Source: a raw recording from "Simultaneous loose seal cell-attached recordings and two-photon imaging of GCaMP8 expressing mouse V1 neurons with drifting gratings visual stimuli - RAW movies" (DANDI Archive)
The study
The authors test jGCaMP8 calcium sensors, delivered by AAV (synapsin promoter), in layer 2/3 of mouse primary visual cortex. In lightly anaesthetised mice they image cell bodies and neuropil while a loose-seal pipette records one neuron's action potentials and full-field gratings drift before the opposite eye.

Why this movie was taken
It is one of many recordings made to compare sensor fluorescence with electrically recorded spikes; it was not chosen for its content. Sensor: jGCaMP8f (brighter as calcium rises); depth about 123 µm. Top panel: fluorescence, fixed contrast. Bottom: dF/F against each pixel's 25th percentile in the clip, black -15.2%, white +82.3%. The recorded putative pyramidal neuron is about 77% from left, 56% from top of each panel. Pixel 0.42 µm. 201 frames, 0-32.8 s; each averages 20 raw frames (122 Hz), about 0.16 s, so faster changes are blurred. Smoothed; motion and bleaching uncorrected, so movement can produce dF/F edges. Gratings (1 Hz): 270° 1.8-3.8 s, 180° 5.8-7.8, 135° 9.8-11.8, 225° 13.8-15.8, 270° 17.8-19.8, 315° 21.8-23.8, 315° 25.8-27.8, 90° 29.8-31.8. Spikes were recorded separately and are not drawn.

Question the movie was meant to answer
Does fluorescence change in the recorded neuron, other cells or neuropil, when, and with what relation to spikes or gratings?

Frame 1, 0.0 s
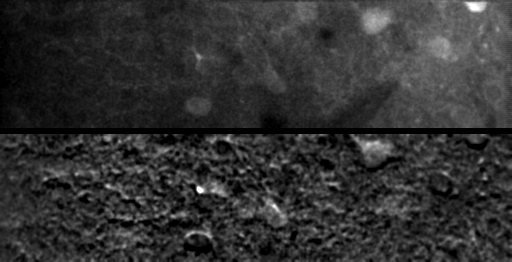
Layer 2/3 neurons of mouse visual cortex sit here in a dense neuropil of dendrites and axons, all expressing jGCaMP8f. When a pyramidal cell spikes, voltage-gated channels admit calcium, the sensor brightens, and buffering and extrusion bring the signal back down. Many of these neurons are known to prefer particular orientations or directions, so the drifting gratings should recruit different cells, while the loose-seal pipette reports one neuron's spikes directly.

No grating has appeared yet, so any activity now is spontaneous. The recorded neuron lies near the tip of a dark wedge, probably the pipette's shadow, and barely stands out from the neuropil; a faint, diffuse dF/F rise at its position may be a small calcium elevation, but one frame cannot settle that. A cell farther from the pipette, with a process running up from its soma, is raised across both, as is a small branching structure, perhaps a dendrite; calcium may be high there. The brighter soma above the recorded cell is also raised, but its dark lower border suggests displacement contributes. Another soma has a bright upper rim and dark interior, which fits movement better than firing. Several somata look filled through the nucleus, possibly from strong expression, so their resting brightness does not by itself indicate activity.

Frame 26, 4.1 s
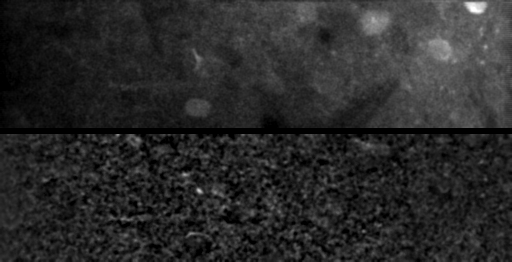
The recorded neuron fired three separate bursts in the first two seconds, all before any stimulus could have driven it. Its soma rose by about two thirds at 0.3 s, fell to a residue by 0.7 s, rose again by about three quarters at 1.0 to 1.1 s, and reached a third peak of about half at 1.8 s before fading into the neuropil by 2.8 s. The pipette recorded 5, 7 and 4 spikes at 0.2, 0.9 to 1.0 and 1.7 s, so each calcium rise reports one short spontaneous burst. The 270° grating began at 1.8 s, too late to have caused the third. The fall between bursts fits jGCaMP8f's fast decay, and the fluorescence faded while the grating drifted, so that stimulus added nothing visible.

The neighbour with the process lost its early signal by 0.7 s, then filled with calcium again through process and soma at 3.6 to 3.8 s, late in the grating, and was dim by 4.1 s. That could be visually driven or spontaneous. The neuropil rose only briefly and weakly near 2.5 s. The small branching structure and upper soma faded slowly while the tissue drifted by about 1 µm, so displacement probably explains most of their early signal.

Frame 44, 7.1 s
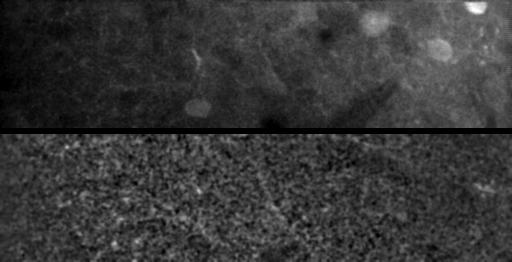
The recorded neuron fired between gratings and then again, more weakly, during the 180° grating. Its soma was at background at 4.1 s, rose through 4.4 s to about 70% above rest at 4.6 s, and was almost gone by 5.6 s. The pipette recorded 9 spikes from 4.3 to 4.6 s, starting 0.5 s after the 270° stimulus ended, so a spontaneous burst is likely but a delayed offset response is possible. At the peak, calcium also rose in the neuron's own process leading toward the upper soma and faintly in one on the opposite side, probably because backpropagating spikes opened calcium channels in proximal dendrites.

A smaller transient of about 30% followed at 6.7 s, after only 3 spikes at 6.6 s and 0.8 s into the 180° grating. It spread into no visible dendrite, and visual drive is possible. A punctum between soma and pipette flashed at 6.6 s, just before the soma peaked, perhaps a bouton or spine.

The neuropil away from the pipette brightened slightly by 6.6 s and further at 7.1 s, and the neighbour's process and soma region became visible again. Both could be visually driven, though slow drift outlines the branching structure and lower soma.

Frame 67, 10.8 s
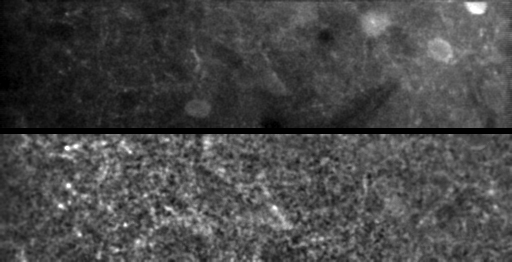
The recorded neuron fired repeatedly from late in the 180° grating into the 135° one, and its first burst overlapped activity in the neighbour. The neuropil and the neighbour with the ascending process rose together through 180°, the neighbour reaching about 45% at 7.7 to 7.9 s. The recorded soma rose slightly at 7.5 s, climbed at 7.9 s and peaked near 80% at 8.0 s, as the pipette recorded 9 spikes from 7.5 to 8.0 s; at 8.4 s it was fading. This burst began during the stimulus, so shared visual drive is possible. A process at the tissue edge near the ring-shaped soma also lit at 7.2 to 7.4 s.

The recorded soma roughly doubled at 8.9 s after 8 spikes between gratings, then peaked again at 9.8 and 10.2 s. The pipette detected 9 spikes from 9.7 to 10.1 s; the first preceded the 135° grating, so that episode began spontaneously, though its later spikes could be visual. Calcium entered dendrites in the larger episodes, as expected for backpropagating bursts.

At 10.8 s the neuropil brightened by about a quarter with scattered puncta, probably boutons or spines, and the neighbour rose again, consistent with shared input.

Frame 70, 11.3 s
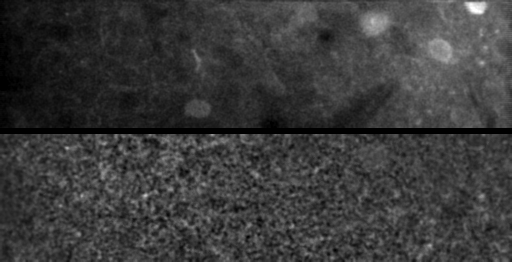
The neuropil and the neighbour's dendrite were losing their calcium signal while the 135° grating was still drifting, so this input was brief rather than sustained. Most bright puncta dimmed by 11.0 s. A small cluster far from the pipette lasted slightly longer, leaving one clear punctum at 11.2 s. By 11.3 s the diffuse signal had fallen from about 25% to about 12% above rest, roughly half, with the fine detail gone first. The neighbour fell in step, from 36% to 11%, and its ascending process kept only a trace at 11.2 s. This decline fits calcium extrusion and jGCaMP8f's fast decay after input stops. With a 1 Hz grating, the inputs may have fired in one phase of the cycle, but a single rise and fall cannot show phase locking. Fine branches also changed appearance in the fluorescence, so a slight focal shift may account for part of the loss of detail.

The recorded neuron produced no new transient, so its 10.2 s transient did not continue as sustained firing through the stimulus. The larger soma above it is faintly and diffusely raised at 11.3 s, too weakly to call firing.

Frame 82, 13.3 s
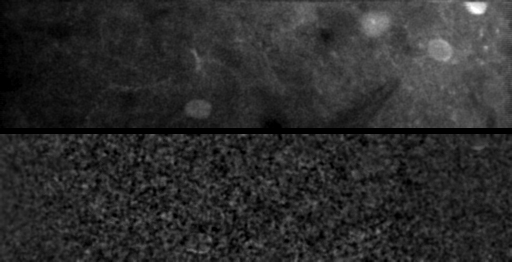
The neuropil took up calcium a second time, now around the end of the 135° grating. After a low at 11.6 s, the dendrites and axons away from the pipette brightened diffusely at 12.0 and 12.3 s, with scattered puncta, then subsided by 12.6 to 13.0 s. The rise brackets the offset at 11.8 s, so it could be input from the last grating cycle, an offset response or spontaneous network activity. A diffuse patch near the neighbour with the ascending process brightened too, as did, faintly, the larger soma above the recorded cell and a process below it at 12.3 s.

One punctum on the far side of the recorded cell flashed alone at 12.6 s and was gone by 13.0 s, probably a single active bouton or spine.

The recorded neuron showed no transient in the 1.5 s after offset, which weakens a general offset response as the explanation for its earlier episodes. Thin rims on two somata at 13.3 s fit tissue movement.

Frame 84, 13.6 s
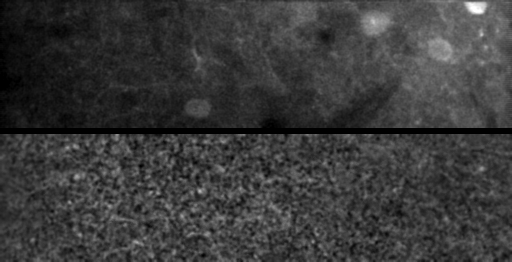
The neuropil away from the pipette probably took up calcium again, this time with no grating on the screen. It was low at 13.3 and 13.4 s, then by 13.6 s had brightened diffusely, with a few scattered puncta and short stretches of thin process. The 135° grating had ended 1.8 s earlier and the 225° grating starts only at 13.8 s, so spontaneous input shared by many axons and dendrites is the likeliest source of any real calcium rise. That makes spontaneous network activity a stronger alternative for the earlier neuropil rises during or around gratings.

The tissue also shifted: the raised rim on the lower soma switched from its lower to its upper edge, and the soma above the recorded cell lost its crisp outline. The thin-process signals, and part of the diffuse rise, may therefore be movement or a focal change.

The recorded neuron showed no transient, so it did not visibly join this rise.

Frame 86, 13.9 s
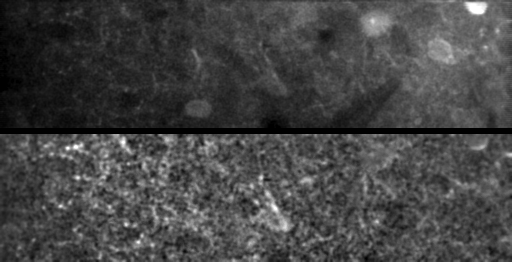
The neighbour with the ascending process took up calcium again, along with the surrounding neuropil, as the 225° grating came on. Its process and the soma region at its base were raised by 13.8 s and still bright at 13.9 s, with the process more sharply defined. The neuropil away from the pipette also brightened, and a cluster of puncta, probably boutons or spines, stayed lit across both frames.

The rise was already present around onset at 13.8 s. Because signals are known to take tens of milliseconds to reach mouse V1, it probably began as spontaneous network activity that the grating may then have reinforced; 0.16 s averaging cannot separate these. The much weaker rise at 13.6 s may have been its beginning.

Movement contributes too: fine branches sharpened and the brightest soma gained a rim along its lower edge. The recorded neuron showed no transient, so it has not visibly responded to this onset so far.

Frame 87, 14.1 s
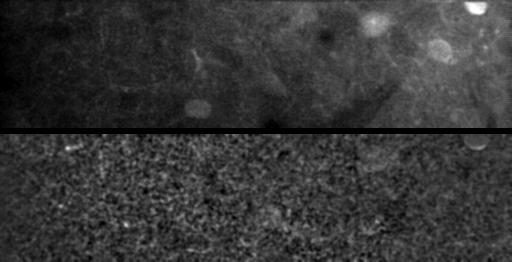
The neuropil and the neighbour with the ascending process lost most of their raised signal within one 0.16 s step, although the 225° grating was only about 0.3 s old. The neighbour's process went from bright to nearly invisible, leaving a faint diffuse patch around its soma region, and most scattered puncta dimmed. Calcium extrusion and jGCaMP8f's fast decay could produce such a fall if the inputs stopped together. The grating therefore did not sustain this rise, which weakens my suggestion that it reinforced it, though a 1 Hz stimulus could still drive cells later in its cycle.

The neighbour's process also blurred in the fluorescence while other thin fibres came into view, so a focal shift probably accounts for part of the loss, and perhaps for part of the preceding rise. One punctum with a short neighbouring segment, far from the pipette, stayed bright, perhaps a still-active bouton or spine. The recorded neuron again showed no transient.

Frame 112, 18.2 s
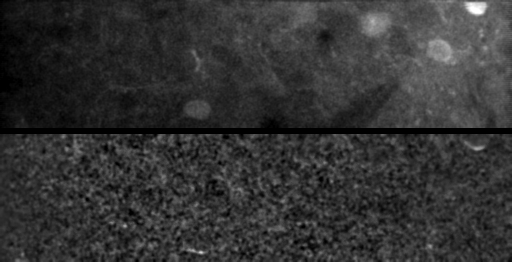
The recorded neuron fired just after the 225° grating, and the network then became active on its own between gratings. The recorded soma was at background at 15.4 s, rose by about 40% at 16.1 s and was dark again by 16.9 s. The pipette recorded 5 spikes at 16.0 s, 0.2 s after offset, so this burst began after the stimulus rather than during it. Spikes have now come within a second of three of four grating offsets, although the burst around the 180° offset began before it, so an offset response deserves more weight than I gave it at 13.3 s. The varied delays and the pre-stimulus bursts still allow spontaneous firing.

The neuropil brightened at 14.8 s with scattered puncta, fell, rose again around the offset at 15.7 to 16.2 s, and after a low at 16.7 s reached about 13% at 17.4 s with no grating on the screen. That last rise was therefore probably spontaneous input shared across the tissue. A tapering structure at the tissue edge, between the upper soma and the brightest one, joined it, peaking at 17.5 s and fading by 18.2 s. It is probably a proximal dendrite with part of its soma, carrying spikes during the same network event.

At 18.2 s, 0.4 s into 270°, neither neuropil nor recorded cell is clearly responding.

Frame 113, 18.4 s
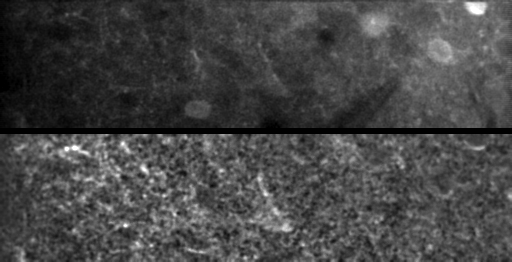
The neuropil away from the pipette and the neighbour with the ascending process took up calcium together, about 0.6 s into the 270° grating. Both were near baseline at 18.2 s; one 0.16 s step later the neuropil was about 24% and the neighbour's soma about 36% above rest, its process stood out, and scattered puncta lit up across the far neuropil. The strongest was a pair of beads joined to a short thin segment, probably boutons along one active axon, though spines on a dendrite are possible.

The delay leaves time for visual drive, perhaps from one phase of the drifting cycle. But the neighbour has now risen with the neuropil around several different directions, so it probably follows shared network input more than one preferred direction, and a spontaneous event remains possible. In other mice, layer 2/3 neuropil is known to respond to gratings and to rise and fall coherently over at least 200 µm (PMC5519560), which fits a rise seen on both sides of the field at once.

The silent lower soma and the ring-shaped soma kept their contrast, so movement is unlikely to explain the rise, although it may alter the thinnest fibres. The recorded neuron showed no transient.

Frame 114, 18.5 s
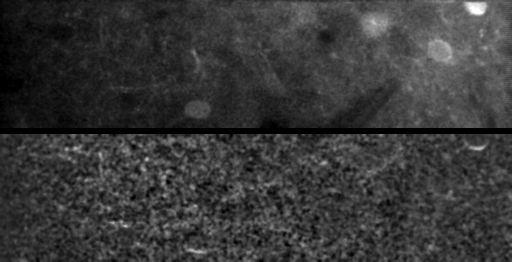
The neuropil and the neighbour with the ascending process lost most of their raised signal within one 0.16 s step, while the 270° grating was still drifting. The neuropil fell from about 24% to 9% above rest and the neighbour from 36% to 12%. The paired beads, probably boutons, dimmed but left a faint residue in the same place, as expected if their axon stopped firing and calcium was being cleared. Most other puncta in the far neuropil fell toward the level of the surrounding tissue.

A brief network event ending at once across the tissue explains this better than movement. The neighbour's soma rose and fell along with its process, while the lower soma and the ring-shaped soma kept the same contrast. Thin horizontal and vertical fibres look a little clearer now, so a slight axial shift may add to the change in the finest processes, but it would not readily produce a rise and fall of the whole neighbour and the diffuse neuropil. With the decline this fast, the event probably lasted no longer than one or two tenths of a second.

The recorded neuron remained without a transient 0.7 s into this grating, so this shared input did not make it fire.

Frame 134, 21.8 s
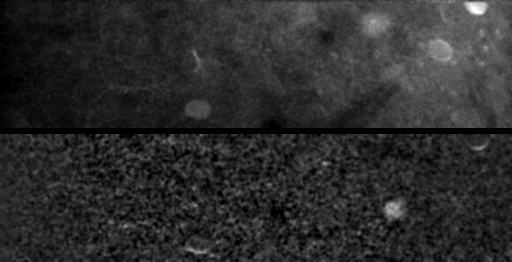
The recorded neuron fired a cluster of bursts after the 270° grating, the largest just before the 315° grating began. It stayed quiet through the rest of 270°, rose in steps from 20.2 s and peaked at 20.7 s, as the pipette recorded 8 spikes from 20.2 to 20.6 s. A smaller peak followed at 21.1 s, and at 21.5 s its soma rose by more than three quarters with calcium in processes on both sides, probably dendrites invaded by backpropagating spikes. Only 2 spikes are listed for 21.4 s, fewer than this rise would suggest; undetected spikes, residual calcium or facilitated calcium entry could explain that. At 21.8 s the soma is fading from this peak, so nothing here was triggered by 315°.

Spikes have now followed four of five gratings within about a second, while most grating time was quiet. This fits offset responses or release from suppression, but varied delays and repeated episodes still allow spontaneous bursting.

The far neuropil kept fluctuating through 270°, rising to about 14% at 19.2 to 19.3 s, then sank to a low from 20.7 to 21.8 s. It was quiet throughout the neuron's strongest firing, so this was not part of a visible local network event.

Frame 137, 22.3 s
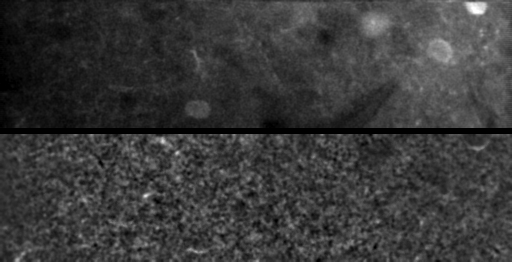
The recorded neuron had stopped firing before the 315° grating began, and its calcium was being cleared. The last recorded spikes came at 21.4 s; its soma fell from its 21.5 s peak through 21.8 s to a trace at 22.1 s, and was almost level with the neuropil by 22.3 s. This steady fall fits extrusion and jGCaMP8f's fast decay, and shows no added response to the grating so far.

The neuropil away from the pipette did the opposite, brightening diffusely from below baseline at 21.8 s to about 10% by 22.3 s. One punctum, probably a bouton or spine, appeared at 22.1 s and strengthened with a short segment at 22.3 s, close to a place that also lit repeatedly between 10.8 and 11.5 s, during the 135° grating. Since 135° and 315° share an orientation, an orientation-tuned input is possible. A curved process at the far tissue edge also rose. A delay of 0.2 to 0.5 s allows visual drive, but shared spontaneous input remains possible. A horizontal fibre faded as other fibres sharpened, so the process signal especially may not be calcium.

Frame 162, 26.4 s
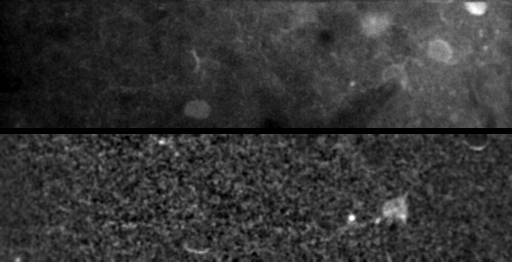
The recorded neuron fired twice around the second 315° grating, once before it and once during it. A weak transient of about 20% at 25.4 s followed 3 spikes at 25.3 s, half a second before onset and therefore spontaneous or a very late offset response. The soma was back at background at 25.7 s and rose by almost 40% at 26.4 s, after 3 spikes at 26.3 s and about 0.5 s into the grating, with calcium in a short process toward the upper soma and a thin, beaded one opposite. Backpropagating spikes probably opened calcium channels in these dendrites. The timing allows visual drive, but the first 315° grating evoked no comparable transient. None appeared within 1.5 s of that grating's end either, which weakens the offset response I favoured.

A nearby punctum flashed with the soma at 26.4 s. It had also flashed at 23.8 s, when the recorded neuron was silent, so it is probably another axon's bouton or a spine receiving its own input.

The neuropil brightened with puncta at 23.0 s and subsided by 23.6 s, rose modestly at 25.6 and 26.2 s, and was lower at 26.4 s. A rounded structure at the tissue corner farthest from the neuron, probably part of a soma, rose strongly at 25.4 s.

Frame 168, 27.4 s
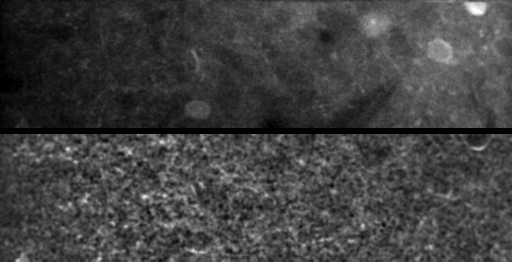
The recorded neuron stopped firing, or nearly so, and cleared its calcium quickly. Its soma fell from bright at 26.4 s to a faint residue at 26.6 s and to the neuropil level by 26.7 s, and both dendritic signals were gone by 26.6 s. Such a fall fits a short burst that ended near 26.4 s, with jGCaMP8f's fast decay. The nearby punctum vanished just as quickly, so it was probably real calcium, though shared timing does not show that it belongs to this cell. At 27.4 s, one full 1 Hz cycle after the peak, the neuron was still silent; this counts against reliable phase-locked drive, although adaptation could suppress a second response.

The neuropil away from the pipette instead brightened diffusely from 26.7 s, with scattered puncta by 27.4 s, probably from shared input, visual or spontaneous. Focus and movement contribute: fine fibres changed, and the upper soma gained a thin raised lower edge without a clear transient.

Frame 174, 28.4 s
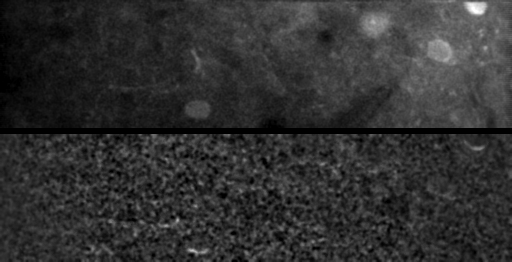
The neuropil held its calcium signal through the end of the 315° grating and then lost it together across the tissue. Dendrites and axons away from the pipette peaked at about 21% at 27.7 s, were still raised at 27.9 s, then fell steadily to a low by 28.4 s, 0.6 s after offset. Beginning at 26.7 s, this rise outlasted the earlier brief ones, as expected if shared input repeated before stopping. Visual drive could explain that, but similar rises without a grating keep spontaneous activity possible.

One punctum far from the pipette, already bright at 27.4 s, peaked at 27.7 s and was gone by 28.0 s, probably a bouton or spine. It sits where a punctum lit during the first 315° grating and during 135°, the opposite direction of the same orientation, and stayed near baseline or rose only weakly in the others so far. It therefore looks like an orientation-selective input, although one or two presentations are few.

A stretch of the horizontal fibre flared at 28.0 s for a single frame and left only an outline at 28.4 s. It also sharpened in the fluorescence, so brief calcium entry and a focal shift both remain possible.

The recorded neuron remained silent through offset, further weakening a reliable offset response.

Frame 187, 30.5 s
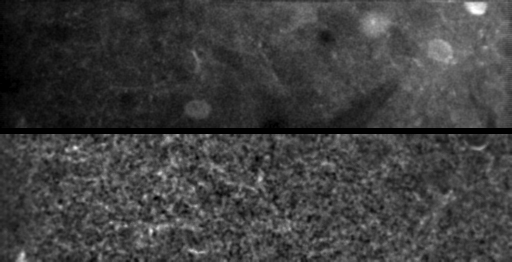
The recorded neuron fired once more while no grating was on the screen, and the neuropil became active only afterwards. The neuron's soma began to rise at 29.0 s, peaked at about 50% at 29.3 s, was down to 20% at 29.5 s and level with the neuropil by 30.2 s. The pipette recorded 7 spikes from 28.9 to 29.3 s, starting 1.1 s after the 315° grating ended and finishing 0.5 s before the 90° grating began, so spontaneous firing is the best explanation. At the peak a process toward the upper soma also lit up, so these spikes probably invaded the proximal dendrite as in the larger episodes. A faint soma beside the pipette shadow rose weakly at 28.7 s, perhaps also spontaneously.

The neuropil away from the pipette stayed low through 29.8 s, then brightened at 30.2 and further at 30.5 s, to about 17%, with scattered puncta. A delay of 0.4 to 0.7 s allows visual drive by 90°, although spontaneous input looks similar. A process below the upper soma and a structure at the far tissue edge also rose, but fibres sharpened, so focus may contribute. The recorded neuron did not join in.

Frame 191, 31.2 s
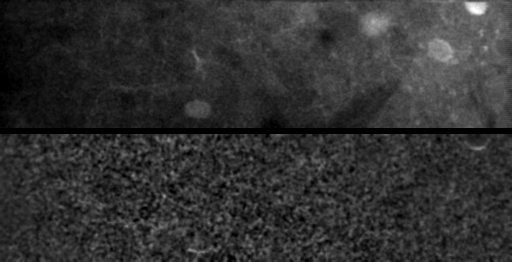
The neuropil lost its calcium signal while the 90° grating was still drifting, so the input that arrived early in this stimulus was not sustained. Dendrites and axons away from the pipette stayed diffusely raised through 30.8 s, then dropped together by 31.0 s and reached a low by 31.2 s. Calcium extrusion and jGCaMP8f's fast decay fit this fall. Input confined to one part of the 1 Hz cycle could produce it, but so could a spontaneous event.

One neurite far from the pipette brightened late: two beads stood out at 30.7 s, became a short curved segment at 30.8 s, and were nearly gone by 31.2 s. They may be boutons or a small dendritic branch. Focus probably contributes, because the adjoining horizontal fibre disappeared in dF/F as the segment peaked and returned at 31.0 s.

The recorded neuron showed no transient up to 1.4 s into the grating, so 90° has not visibly driven it so far.

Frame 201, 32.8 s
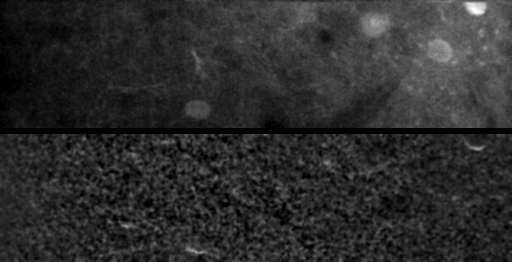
The neuropil took up calcium again late in the 90° grating, then cleared it as the stimulus ended. From the low at 31.2 s, dendrites and axons away from the pipette brightened to about 14% with scattered puncta at 31.5 s, were fading by 31.7 s and were low by 32.3 s. This rise came about 1 s after the one at 30.5 s, close to one period of the 1 Hz grating. Visual input at a particular phase could produce that spacing, but the neuropil has fluctuated just as strongly and about as fast between gratings, so two rises do not favour either cause. A short curved neurite far from the pipette, apparently the one active at 30.8 s, lit up too and faded by 32.3 s, so repeated activity is plausible there.

Tissue displacement explains the persistent lower rims on two somata, the one-sided outline of the small branching structure at 32.3 to 32.5 s, and probably the lingering horizontal fibre.

The recorded neuron stayed quiet through 90° and for 1 s afterwards. Its episodes across the movie therefore fit intermittent, largely spontaneous bursting better than a reliable grating or offset response.

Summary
Layer 2/3 neurons admit calcium through voltage-gated channels when they spike. jGCaMP8f reports that rise, which extrusion and buffering then reverse. The recorded neuron was dim at rest and fired in brief episodes, with somatic peaks at 0.3, 1.1, 1.8, 4.6, 6.7, 8.0, 8.9, 9.8, 10.2, 16.1, 20.7, 21.1, 21.5, 25.4, 26.4 and 29.3 s, and a small step at 7.5 s. Most cleared within about 0.5 s. The larger ones also raised calcium in proximal dendrites, probably through backpropagating spikes.

The neuropil, a mixture of axons and dendrites, followed a different schedule. It brightened by about 10-25% on both sides of the field, for example around 7.7, 10.8, 12.0-12.3, 13.9, 17.4, 18.4, 19.2, 22.3-23.0, 26.7-27.9, 30.2-30.8 and 31.5 s, then fell together, consistent with brief shared input. A neighbour with an ascending process was active alone at 3.6 s and with the neuropil at 7.7-7.9, 10.8, 13.9 and 18.4 s. A probable dendrite at the tissue edge flashed at 17.5 s and a probable soma in one corner at 25.4 s. Most bright somata showed only movement rims.

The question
Yes, with limits. The recorded neuron's fluorescence follows its spikes: every listed spike episode had a somatic rise in the same or next few frames, no clear rise lacked spikes, and larger rises generally went with more spikes (about 20-40% for 3 spikes, 45-100% for 7 to 9). An exception is 21.5 s, where 2 listed spikes went with one of the larger rises.

Its firing has no reliable relation to gratings. Of 85 spikes, 61 fell in episodes wholly outside the gratings, 6 wholly inside and 18 in two episodes crossing an edge. That bias toward gaps could be suppression or an irregular offset response, but chance placement of bursts would explain it too.

The neuropil does follow the gratings on average: it was about 5% brighter during them, a difference few time-shifted comparisons matched, and another cell's movie from this mouse and one from another mouse showed the same sign. Layer 2/3 neuropil elsewhere also responds reliably to gratings (PMC5519560). But rises at 13.6-13.8 and 17.4 s began without one, so spontaneous network events contribute, and locking to the 1 Hz cycle was not evident. One or two presentations per direction cannot establish tuning.

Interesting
1. The recorded neuron and the neuropil were weakly anticorrelated: the neuropil was low through the bursts at 4.6, 20.7-21.5 and 29.3 s, and the neuron was silent during the neuropil rises at 13.9 and 18.4 s. The burst at 8.0 s overlapped a rise. The neuron may receive different input, or inhibition, during these events. Confidence is low to moderate. Repeating this over the other recordings of this cell, then whole-cell recording of synaptic currents, would test it.

2. Dendritic calcium accompanied the episodes at 4.6, 8.0, 8.9, 9.8, 20.7, 21.5, 26.4 and 29.3 s, but not clearly those at 6.7 or 25.4 s. It was clearest when the soma was brightest, yet 3 spikes at 26.3 s lit dendrites and 3 at 6.6 s did not, so spike number alone does not set the spread. Spike timing within the burst or dendritic state may matter. Confidence is moderate. Compare dendritic signal with spike count and interval, using volumetric imaging.

3. One far punctum lit during both 315° gratings and during 135°, and hardly in the other directions or in the gaps. It may be a bouton or spine carrying orientation-selective input within neuropil that responds to every direction. A second punctum, beside the recorded neuron, flashed with it at 26.4 s but without it at 23.8 s, so it is probably not simply filled by that cell's spikes. Confidence is low to moderate. More repeats per direction, with sparse labelling of axons or dendrites, would decide.

